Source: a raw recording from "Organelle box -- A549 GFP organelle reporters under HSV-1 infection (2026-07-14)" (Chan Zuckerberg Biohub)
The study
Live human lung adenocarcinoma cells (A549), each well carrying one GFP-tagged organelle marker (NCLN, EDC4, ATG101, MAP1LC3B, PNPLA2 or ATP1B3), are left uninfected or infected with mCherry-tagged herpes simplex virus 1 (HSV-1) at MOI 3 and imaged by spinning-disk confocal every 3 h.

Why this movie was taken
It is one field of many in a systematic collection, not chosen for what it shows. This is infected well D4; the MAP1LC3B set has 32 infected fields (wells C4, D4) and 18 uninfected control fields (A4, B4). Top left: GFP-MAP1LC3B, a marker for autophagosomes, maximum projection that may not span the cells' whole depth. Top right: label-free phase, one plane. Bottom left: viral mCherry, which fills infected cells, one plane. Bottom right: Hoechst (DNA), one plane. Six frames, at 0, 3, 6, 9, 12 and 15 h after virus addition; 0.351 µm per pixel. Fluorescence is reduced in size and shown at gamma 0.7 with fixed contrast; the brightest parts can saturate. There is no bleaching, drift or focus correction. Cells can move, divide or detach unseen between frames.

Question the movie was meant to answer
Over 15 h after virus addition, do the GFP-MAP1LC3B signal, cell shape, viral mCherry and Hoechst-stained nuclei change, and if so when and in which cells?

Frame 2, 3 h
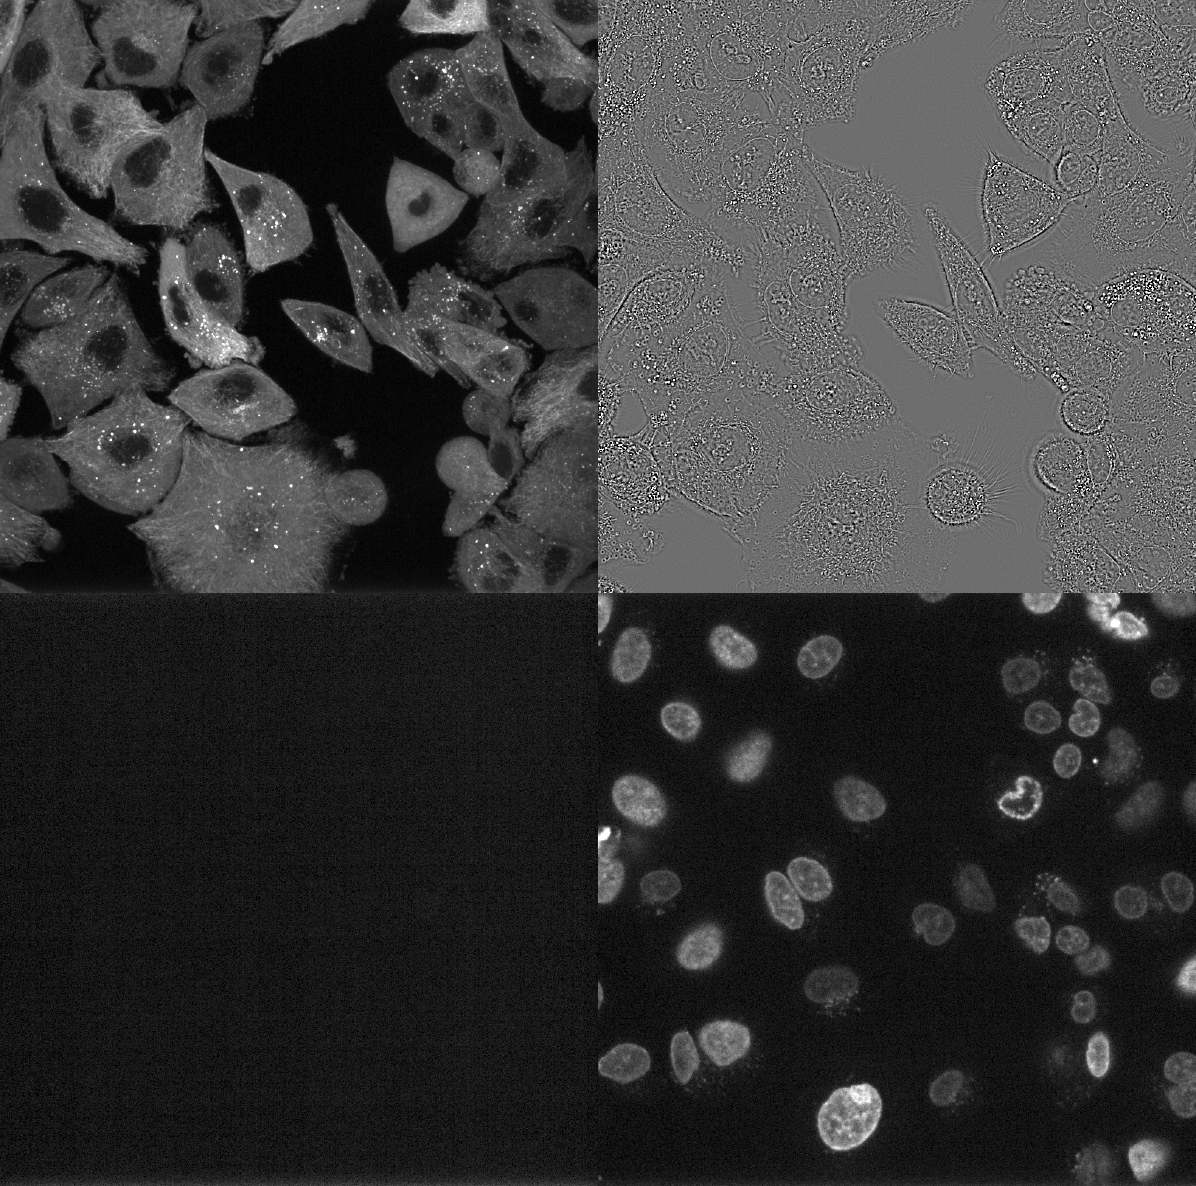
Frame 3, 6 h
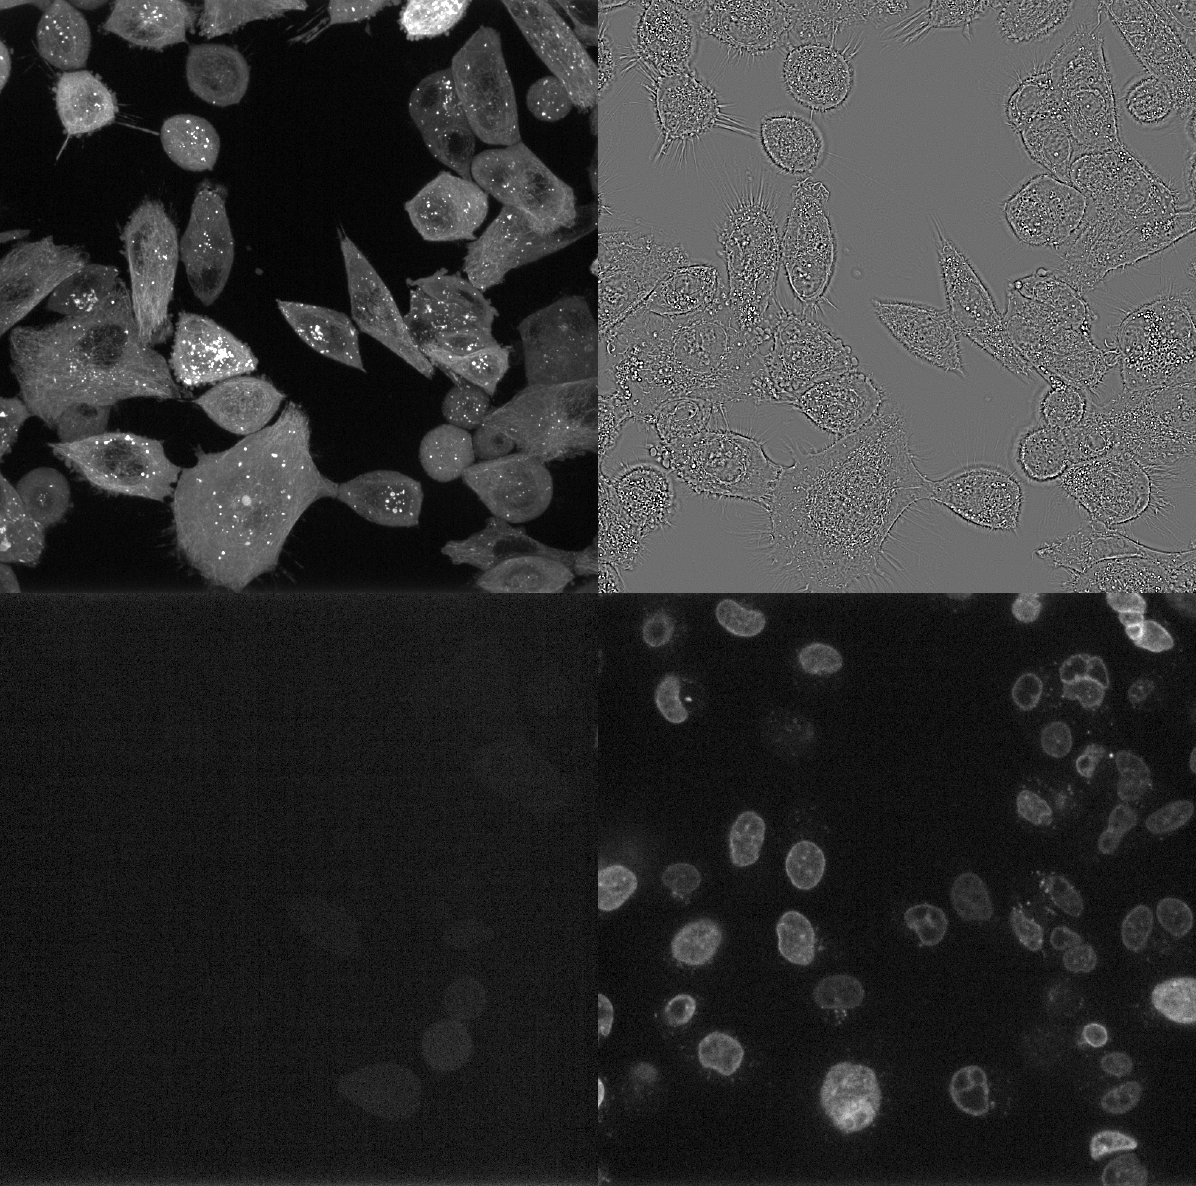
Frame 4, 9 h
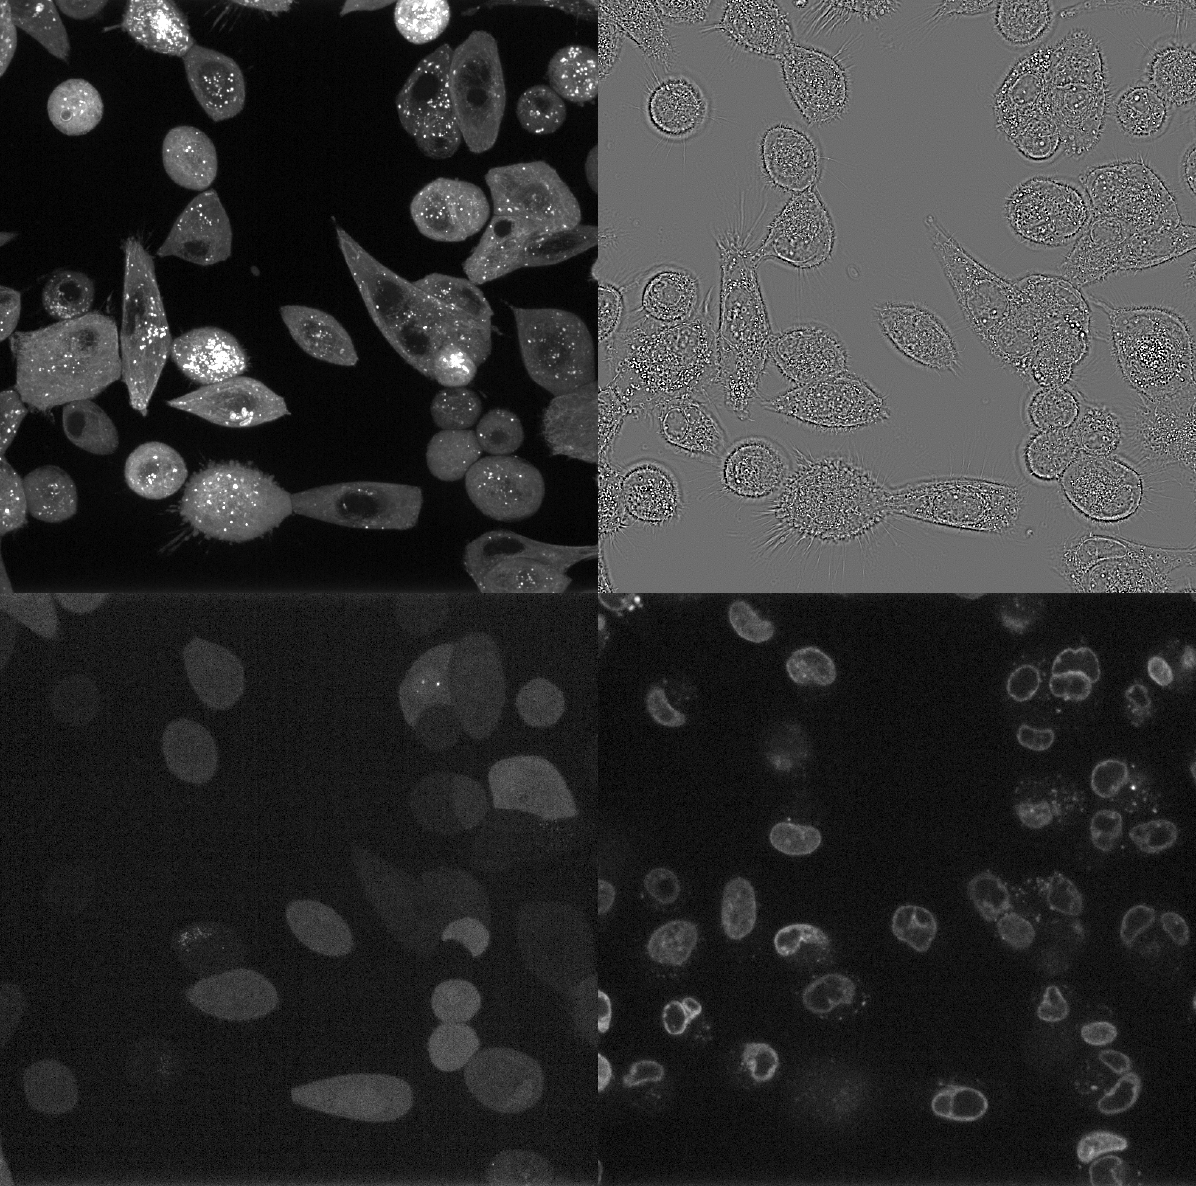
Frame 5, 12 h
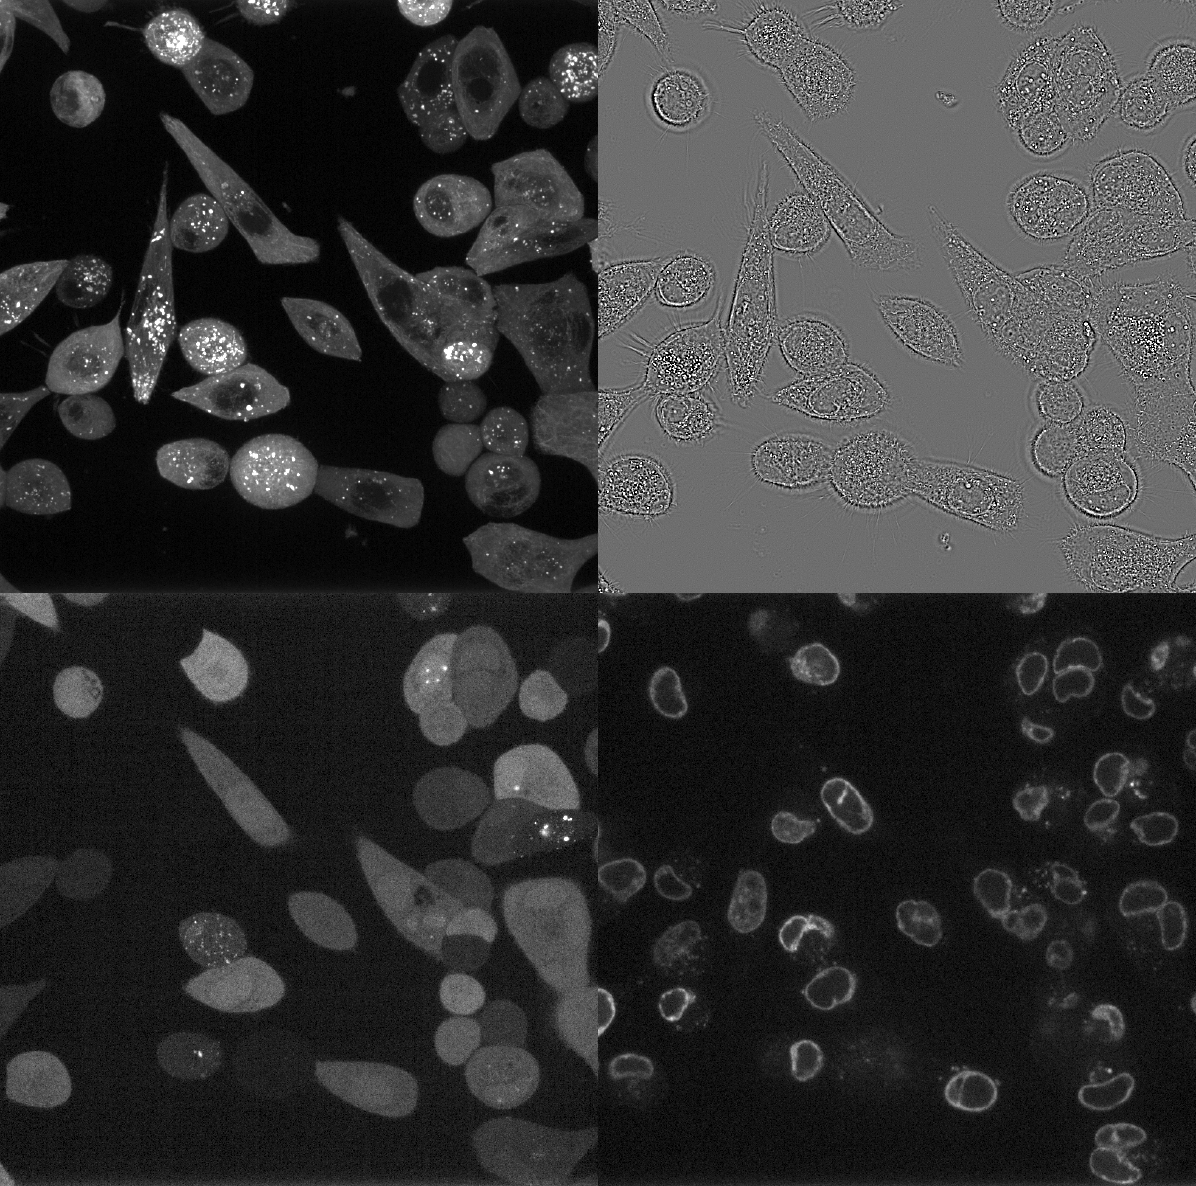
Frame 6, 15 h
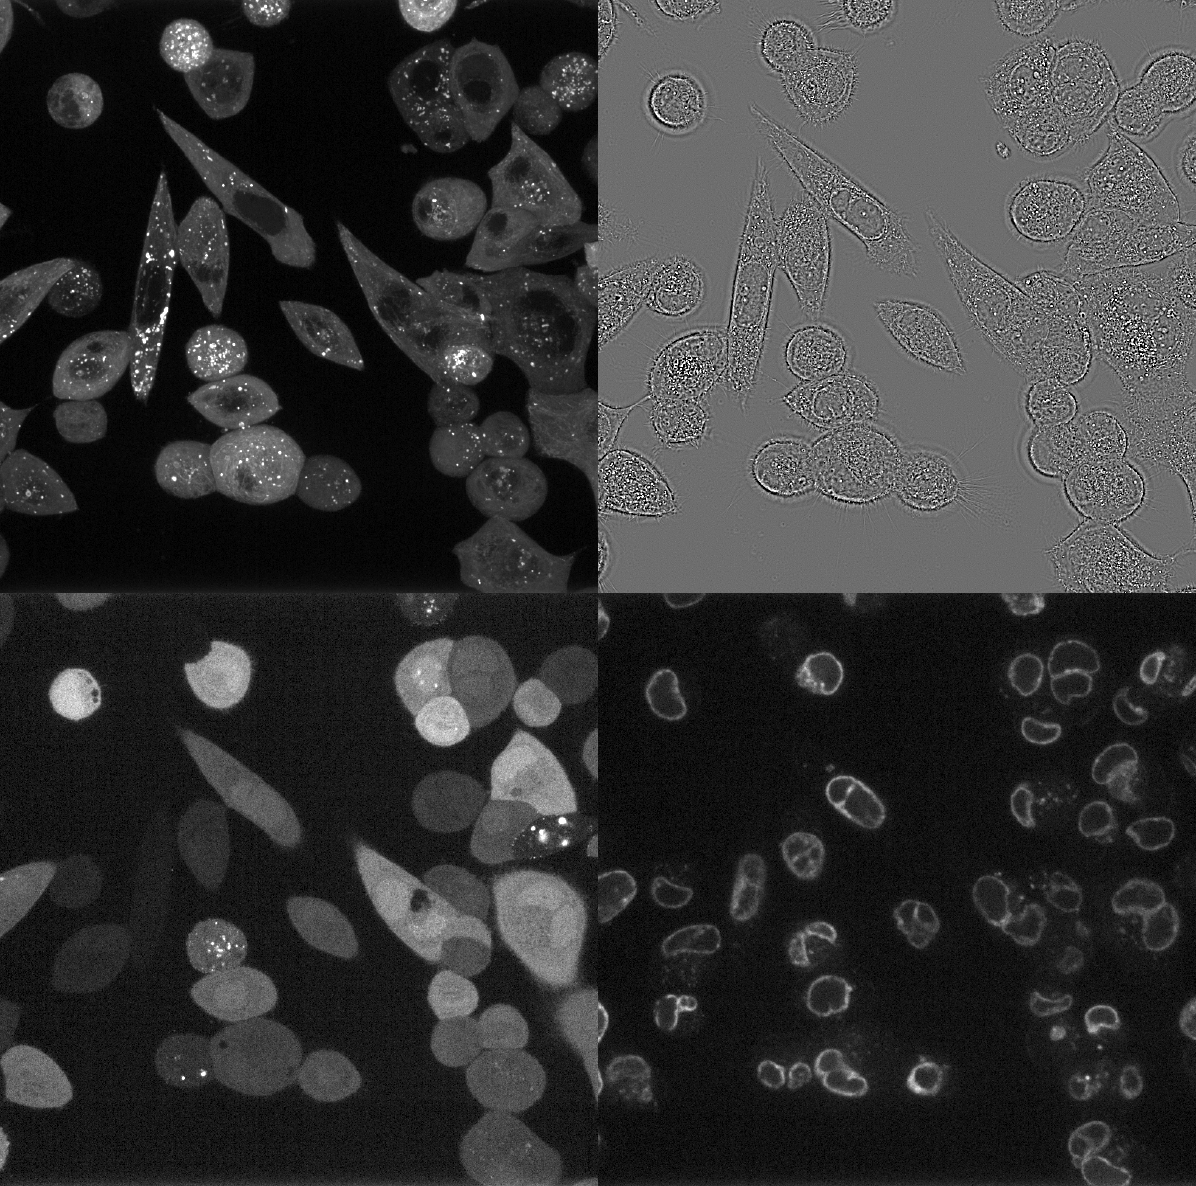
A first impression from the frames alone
The most LC3-loaded cells are often the last to express viral mCherry, beside neighbours that express it strongly. Seen: the packed cell has dense LC3 at 6 h without detectable mCherry and only weak reporter at 9 h. The tall spindle fills with puncta and is barely positive at 15 h. The LC3-rich top cell lacks clear mCherry at 12-15 h although it presses a notch into one of the brightest infected cells. Inference: high autophagosome load may delay viral gene expression, or a slow infection may leave time for LC3 to build up. Known: HSV-1 encodes autophagy antagonists (ICP34.5, Us11), so either direction is plausible. Late cells share the same virus exposure, so the difference seems to be between cells. Few cells were followed, and LC3 is a projection while mCherry is one plane.

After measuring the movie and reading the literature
Autophagosome-laden cells lag in switching on herpes reporter
In one herpes-infected well, cells packed with an autophagosome marker at 12 hours usually show little viral fluorescence, but whether that marker load delays the virus or is simply lost once infection takes hold could not be settled, because a second well gave conflicting results.

What is seen. In the main field at 12 h, none of the 16 brightest infected cells is packed with LC3 spots, against 8 of 24 dimmer ones. Across 40 cells mCherry falls as LC3 load rises (rho -0.53), whatever the disc position or spot threshold. The named cells behave as described: the top cell remains near background to 15 h while the neighbour it indents becomes one of the brightest, and the indentation shows that the mCherry plane cuts through it. 'Last' is too strong: three of 12 packed cells had mCherry of 20 or more, and three of nine dark cells were LC3-poor. A second field of the same well repeats the correlation. In the other well one field has it, but diffuse GFP accounts for it, and one does not.

What it means cannot be settled here. A delay predicts that LC3 load before onset foretells lateness. In D4 it did not reach significance (rho -0.19 and -0.12 at 6 h), but in C4_8 it did (-0.60, n=17), and the three fields pooled give -0.27 (n=65, p=0.03, uncorrected). At 9 h the sign reverses (+0.20, n=43, p=0.20). The evidence for a delay is therefore weak and inconsistent, but not absent.

A stage effect predicts that LC3 builds up before onset and is lost afterwards. In D4 this holds: after onset diffuse GFP falls in 40 of 43 cells and spot load in 36 of 43, and time-matched reporter-negative neighbours gain spots between 9 and 12 h (p=0.0003 and 0.002). Yet spots relative to remaining GFP do not fall significantly, so loss of the tagged protein, not clearance of autophagosomes, is what I saw. The difference is gone at 12-15 h, and C4 does not repeat it: spot load rose in 17 of 35 reporter-positive intervals. I rate it likeliest, at about 45%.

Unequal GFP-LC3 amounts contribute, and projection of thick rounded cells may contribute, though the densest cell is a flat spindle. Flux, autophagy knockout and virus mutants are untested, and no cause is shown.

Nothing in the record reports this. The nearest opened paper found LC3 clusters mainly in HSV-1 antigen-negative neurons of infected ganglia (PMC6401484); early stimulation then restraint of autophagy is reviewed in PMC9655901. What remains as new is a live example in an epithelial line, strong in one well, from unblinded, hand-placed measurements at 3 h sampling. The fields of one well are not independent replicates.

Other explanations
1. Autophagy, or a state that brings it, delays viral expression (about 25%). For: C4_8 rho -0.60 (n=17); pooled 6 h rho -0.27 (n=65, p=0.03); 5 of 7 LC3-packed reporter-negative cells at 6 h in D4 end in the dimmer half, against 19 of 41 others. Against: D4 fields alone -0.19 and -0.12 (p=0.35, 0.58); LC3 at 9 h gives +0.20 pooled over four fields (n=43, p=0.20); spindle and giant cell are LC3-ordinary at 6 h (8%) yet late; the D4_14 giant has 21% at 6 h and is already positive. The method does find a real link: mCherry at 9 vs 12 h, 0.80 and 0.90.
2. Slow infection leaves time for build-up (the first reader's second option; overlaps the stage effect, counted there). For: median peak load by onset 6/9/12/15/later h is 8.5/12.7/14.9/15.0/23.2% (n=12/26/13/3/6). By field rho 0.37 (p=0.04) and 0.29 (p=0.13, not significant). Against: reporter-negative cells in C4 gained spots in only 3 of 13 intervals.
3. Cell-to-cell difference in GFP-LC3 amount (about 20% as main cause). For: spots and diffuse GFP correlate 0.48-0.72; pooled over 133 cells mCherry vs spots at fixed GFP -0.16 (p=0.06), vs GFP at fixed spots -0.30 (p=0.0002); accounts for C4_8 at 12 h. Against: GFP at 6 h predicts weakly (-0.22, n=65, p=0.07).
4. Rounding, thickness or plane mismatch (about 10%). For: many packed cells are round. Against: flat spindle, notches, and round bright cells with 0-6% load.

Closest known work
Nearest opened: PMC6401484 (passages read). In HSV-1-infected mouse ganglia LC3 clusters form mainly in antigen-negative neurons and only occasionally in antigen-positive ones. Same: LC3 accumulation and viral antigen largely exclude each other cell by cell. Differs: neurons, fixed tissue, days, interferon-linked clusters. Left as new: the same exclusion seen live in A549 cells in one well, with a time course around reporter onset that holds in D4 only.
PMC9655901 (sections read; review): early HSV-1 infection usually stimulates autophagy, then ICP34.5 and Us11 restrain it, depending on cell type. It cites McFarlane 2011 (early induction in fibroblasts), which I could not find to open.
PMC6570482 (passages read): live single cells vary in HSV-1 onset; LC3 not imaged.
PMC12294389 (passages read): infected cells show little cytoplasmic LC3B; overexpressed GFP-LC3 can aggregate.
PMC10374626 (word search, no autophagy or LC3 match): cell state predicts HSV-1 progression.

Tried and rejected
Automatic watershed over-split touching cells; discs placed by hand instead. My first conclusion, that early LC3 does not predict delay and that GFP loss explains the pattern, rested on D4 alone. Adding tracked C4 cells contradicted both parts in places, so it is withdrawn as a general claim. Bleaching: control GFP falls 13-24% over 15 h, less than the drop of about 35% in the cohort median across one interval after onset in D4, but not clearly distinguishable in C4. Spots at fixed GFP: significant in no field. Not done: 0-3 h tracking, thickness correction, blinded placement, correction for multiple tests, 15 h tracking outside the main field, 6 h tracking in C4_13.

